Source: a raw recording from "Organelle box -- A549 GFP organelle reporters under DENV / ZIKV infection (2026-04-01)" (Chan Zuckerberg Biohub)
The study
Live human lung adenocarcinoma cells (A549), each well carrying one GFP-tagged organelle marker, were imaged in 3D every 6 h on a spinning-disk confocal, either uninfected or after dengue or Zika virus was added, in two replicate wells per condition.

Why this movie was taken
It is one of 16 Zika fields with the TOMM20 marker (wells B5, B6); dengue and uninfected fields serve for comparison. This field is from well B6. Left: GFP-TOMM20, marking the mitochondrial outer membrane, as a maximum projection that may not span the whole cell depth (gamma 0.7; brightest parts can saturate). Right: label-free phase, one plane, of the same field. Four frames, at 0, 6, 12 and 18 h after the first; filming began a few hours after virus was added, exact delay and dose not given. 0.352 µm per pixel, each panel about 210 µm wide. No channel shows which cells are infected, and nuclei and cell borders have no stain shown. Cells can move, divide or detach unseen between frames; bleaching, drift and focus are uncorrected. Fields of one well may overlap. The field was not chosen for what it shows and may be uneventful.

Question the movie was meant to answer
Do the mitochondria and the overall appearance of cells in a Zika-exposed well change over 18 h, and if so, in which cells and how?

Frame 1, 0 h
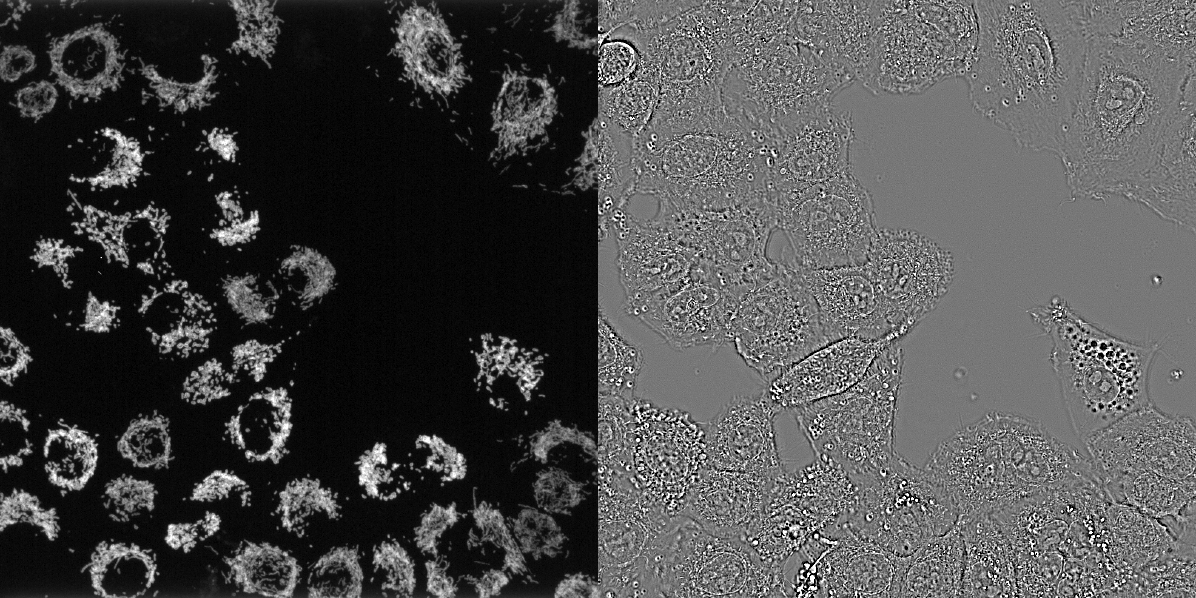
A549 cells are lung epithelial cells that grow as adherent sheets, and here they form islands around a cell-free gap. Their mitochondria make ATP, host the antiviral adaptor MAVS on their outer membrane, and constantly fuse, divide and move along microtubules. TOMM20, a receptor of the outer-membrane protein import complex, outlines them. Zika replicates on remodelled ER, which contacts mitochondria; other studies report altered mitochondrial fission and fusion in flavivirus infection, with direction depending on virus and cell type. The movie asks whether such change appears here.

A few hours after virus addition, the population is mostly spread and attached, but its mitochondria already differ from cell to cell. Most cells gather them into rings or crescents around the nucleus, leaving the outer cytoplasm sparsely occupied. Some hold short rods and grains, some ring-like in the close-up, whereas neighbours and the broad cells across the gap keep finer, more thread-like networks. One cell at the gap edge is packed with large round inclusions, probably vacuoles or lipid droplets, and has coarse, clumped mitochondria; a cell in the lower-left island is also heavily granular. Ordinary variation in stress, cell cycle or reporter level could explain this diversity, so it is a baseline rather than evidence of infection.

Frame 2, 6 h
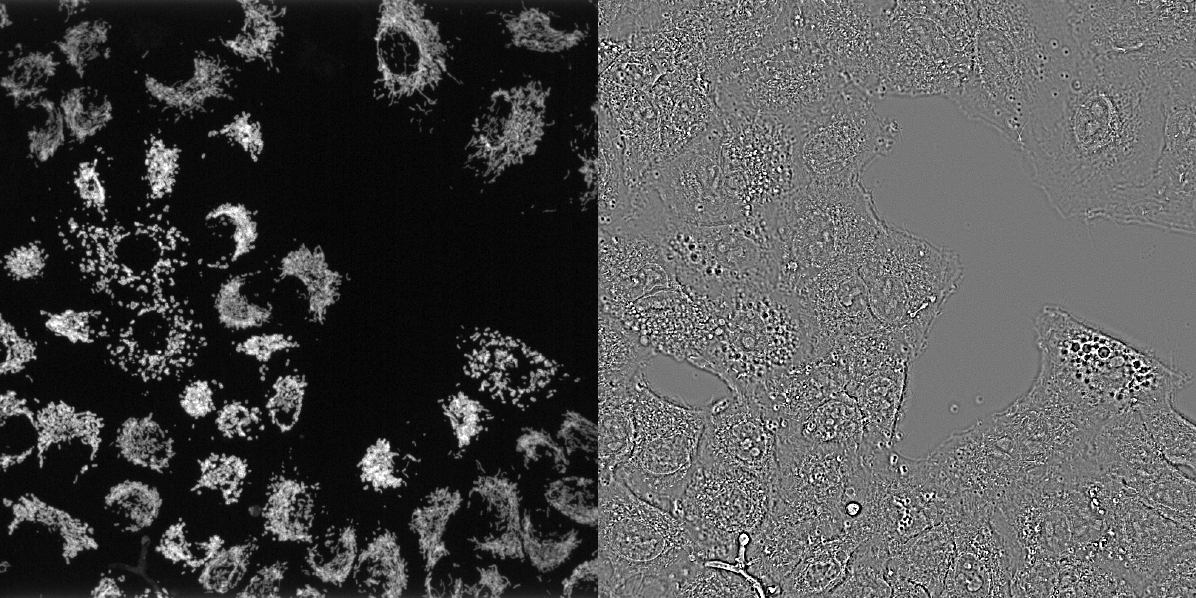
In two adjacent cells of the left island, mitochondria have broken up and dispersed. The cells in the same place at 0 h, probably the same ones, held short rods clustered near the nucleus; now separate grains and tiny rings are scattered through the cytoplasm around each nucleus. Because TOMM20 marks the outer membrane, the rings suggest rounded, perhaps swollen mitochondria. Fission outpacing fusion is the likely process, and cell spreading may add to the scatter.

Both cells now also contain conspicuous round inclusions, probably vacuoles or lipid droplets, resembling those in the gap-edge cell. That cell remains attached, its coarse mitochondria now spread among its inclusions. The shared pairing suggests a common stressed state. Zika causes vacuolation in other cell types, but infection is unproven here and metabolic stress could do the same.

Most neighbours keep compact perinuclear crescents, and cells across the gap retain threads, so the change is cell-specific. Meanwhile cells beside the gap have spread into it, so the population remains motile and adherent.

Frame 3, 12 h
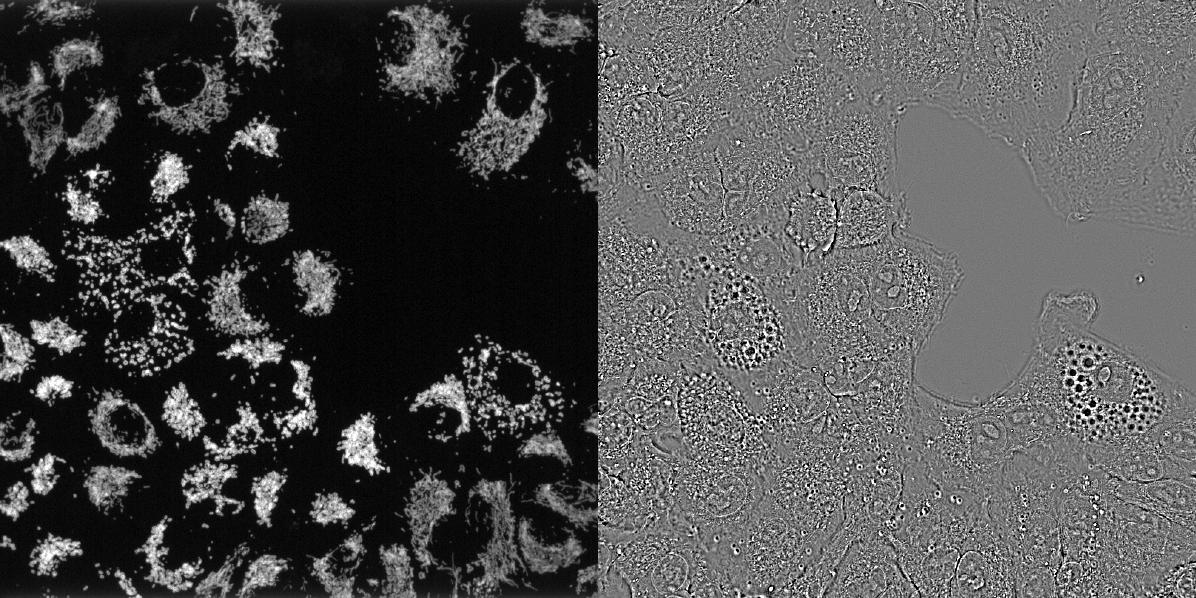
The vacuolated, fragmented state deepens in the cells that already had it rather than spreading through the sheet. The lower of the two left-island cells now packs round inclusions, up to nearly 3 µm across, around its nucleus, and its mitochondria stay as separate grains and tiny rings, so fusion has not restored a network. Its upper neighbour remains fragmented with only a few inclusions. The gap-edge cell has more inclusions than before and its mitochondria are more separated, yet it extends a lobed protrusion into the gap, so it is alive and able to move its edge.

Just below the pair, a cell full of finer granules keeps a ring of short rods and threads. Its granules look bright and dense where the inclusions look dark, so they are probably a different structure, and this cell does not show what vacuolation does to mitochondria. Swollen endosomes, ER-derived vacuoles or lipid droplets could all form the dark inclusions; Zika is one candidate cause.

Elsewhere, the sheet narrows the gap and all but closes the small hole in the left island. Near the gap, two rounded cells of similar size meet along a straight border where a single spread cell lay 6 h earlier, so they are most likely sisters from a recent division; their unequal TOMM20 signal may reflect height or unequal sharing of mitochondria.

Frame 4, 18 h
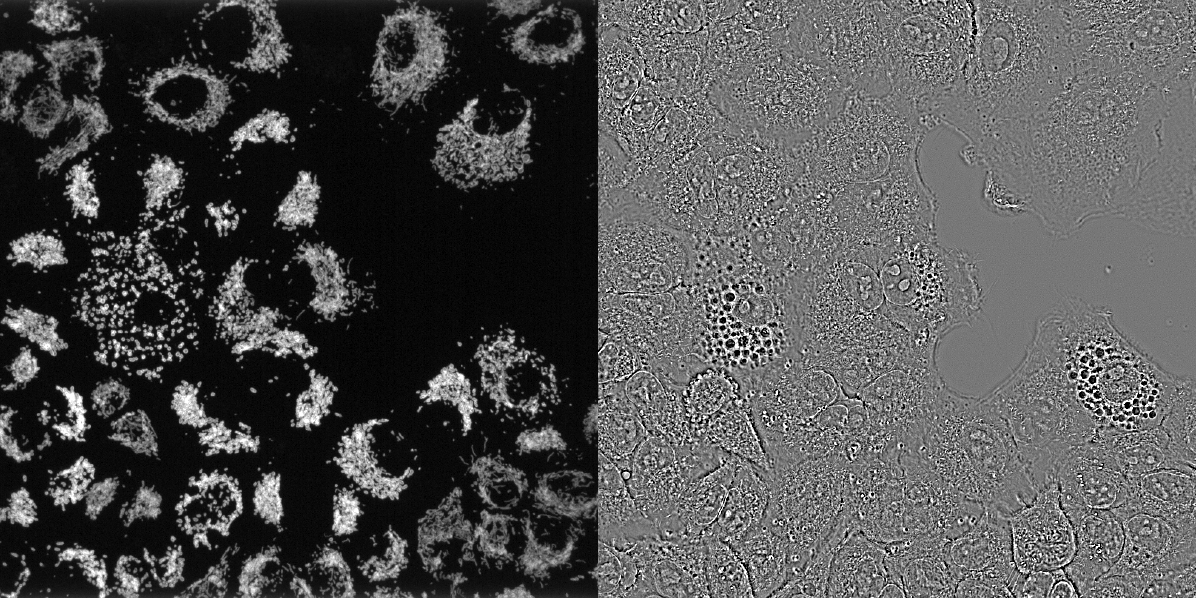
Vacuolation, fragmentation and swelling now appear in different combinations in different cells. The lower left-island cell keeps its large inclusions, and its mitochondria remain isolated grains and tiny rings around the nucleus, so fragmentation has lasted about 12 h without visible death. The gap-edge cell keeps its inclusions but draws its mitochondria into a closer perinuclear ring, perhaps a partial recovery or just rearrangement, as its lobed protrusion gives way to a broad margin. On the opposite side of the gap, a cell that held only fine granules now has distinct small inclusions while keeping clustered rods and threads, so vacuolation may come first or arise independently.

A broad cell across the gap changes without vacuolating: its threadlike mitochondria are now crowded to one side of the nucleus as short thick loops and some hollow spheres up to about 3 µm wide. Such rounding suggests swelling, while its broad neighbour keeps threads, so focus alone is an unlikely cause.

Division probably continues. Two smaller clusters replace the granular cell's single ring below the left pair, and another two replace one cell just beneath them. The two rounded cells have re-spread, another near the lower edge of the sheet has contracted onto retraction fibres, and the gap narrows further. Most cells keep compact clusters or networks; Zika could cause the exceptions, but infection is unmarked.

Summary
A549 mitochondria constantly fuse, divide and move along the cytoskeleton, so their outline reflects each cell's state. At 0 h, TOMM20 shows compact perinuclear clusters in most cells and finer threads in others, and one gap-edge cell is already full of large inclusions with coarse, clumped mitochondria. By 6 h, two adjacent cells in the left island, probably the same cells seen at 0 h, have mitochondria scattered as grains and tiny rings, and both hold inclusions. From 12 h the lower of the two is packed with inclusions, and at 18 h it remains vacuolated and fragmented, while its upper neighbour is hard to separate from it. The gap-edge cell survives throughout and by 18 h has a tighter mitochondrial ring. At 18 h another cell beside the gap has distinct inclusions without scattered mitochondria, and a broad cell across the gap has exchanged threads for swollen-looking loops and spheres. Meanwhile the gap shrinks from about 8,100 to 3,800 µm² and several cells probably divide, so the sheet stays adherent, motile and proliferating.

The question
The movie answers this partly. Mitochondria and cell appearance do change, but lastingly in only a few cells: the left pair from 6 h, and the broad cell by 18 h. Most others keep compact clusters or networks, and no wave of rounding or death crosses the sheet. That does not exclude infection: in one study, Zika-infected A549 cultures began to round at about 24 h after infection (PMC9431523). Two uninfected fields and three other Zika fields, one from this well, contain no cell packed with round inclusions like these, although one other Zika field has a cell with a smaller, irregular group at 18 h. Scattered mitochondria are less distinctive, since some cells in other Zika fields have them too and the strongest uninfected regions come part of the way. The full state is therefore rare rather than a response of the whole well. Zika as its cause remains unproven, because infection is unmarked, the fields are few and the gap-edge cell was vacuolated by the first frame.

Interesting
1. The large inclusions are dark where nucleoli and the granules of some other cells look bright. Lipid droplets have a high refractive index (PMC6027917), so they would be expected to look bright, and these inclusions may instead be fluid-filled vacuoles. Confidence is low to moderate, because in another Zika field one cell's granules appear to change from bright to dark between frames, so size or focus may reverse contrast. Lipid dye, an ER marker, an endolysosomal marker and a focal series would identify them.

2. Two heavily vacuolated cells persist for at least 6–18 h, and the gap-edge one moves its margin. Other work describes Zika-induced, ER-derived vacuolation ending in paraptosis-like death (PMC6971992), so this may be a slower or different, tolerated state. Persistence is fairly certain; its meaning is a guess. Frequent imaging with a death dye, followed by viral antigen staining, would test it.

3. The broad cell's mitochondria turn from threads into loops and hollow spheres, up to about 3 µm wide, without large inclusions, while its broad neighbour keeps threads. This may be a second route of mitochondrial change, swelling rather than scattering. Swollen mitochondria have been reported in some Zika-infected cells (PMC7785723), but ageing, light or metabolic stress could do the same. Confidence is moderate for the shape change and low for the cause. A membrane-potential dye and viral antigen staining would separate these.

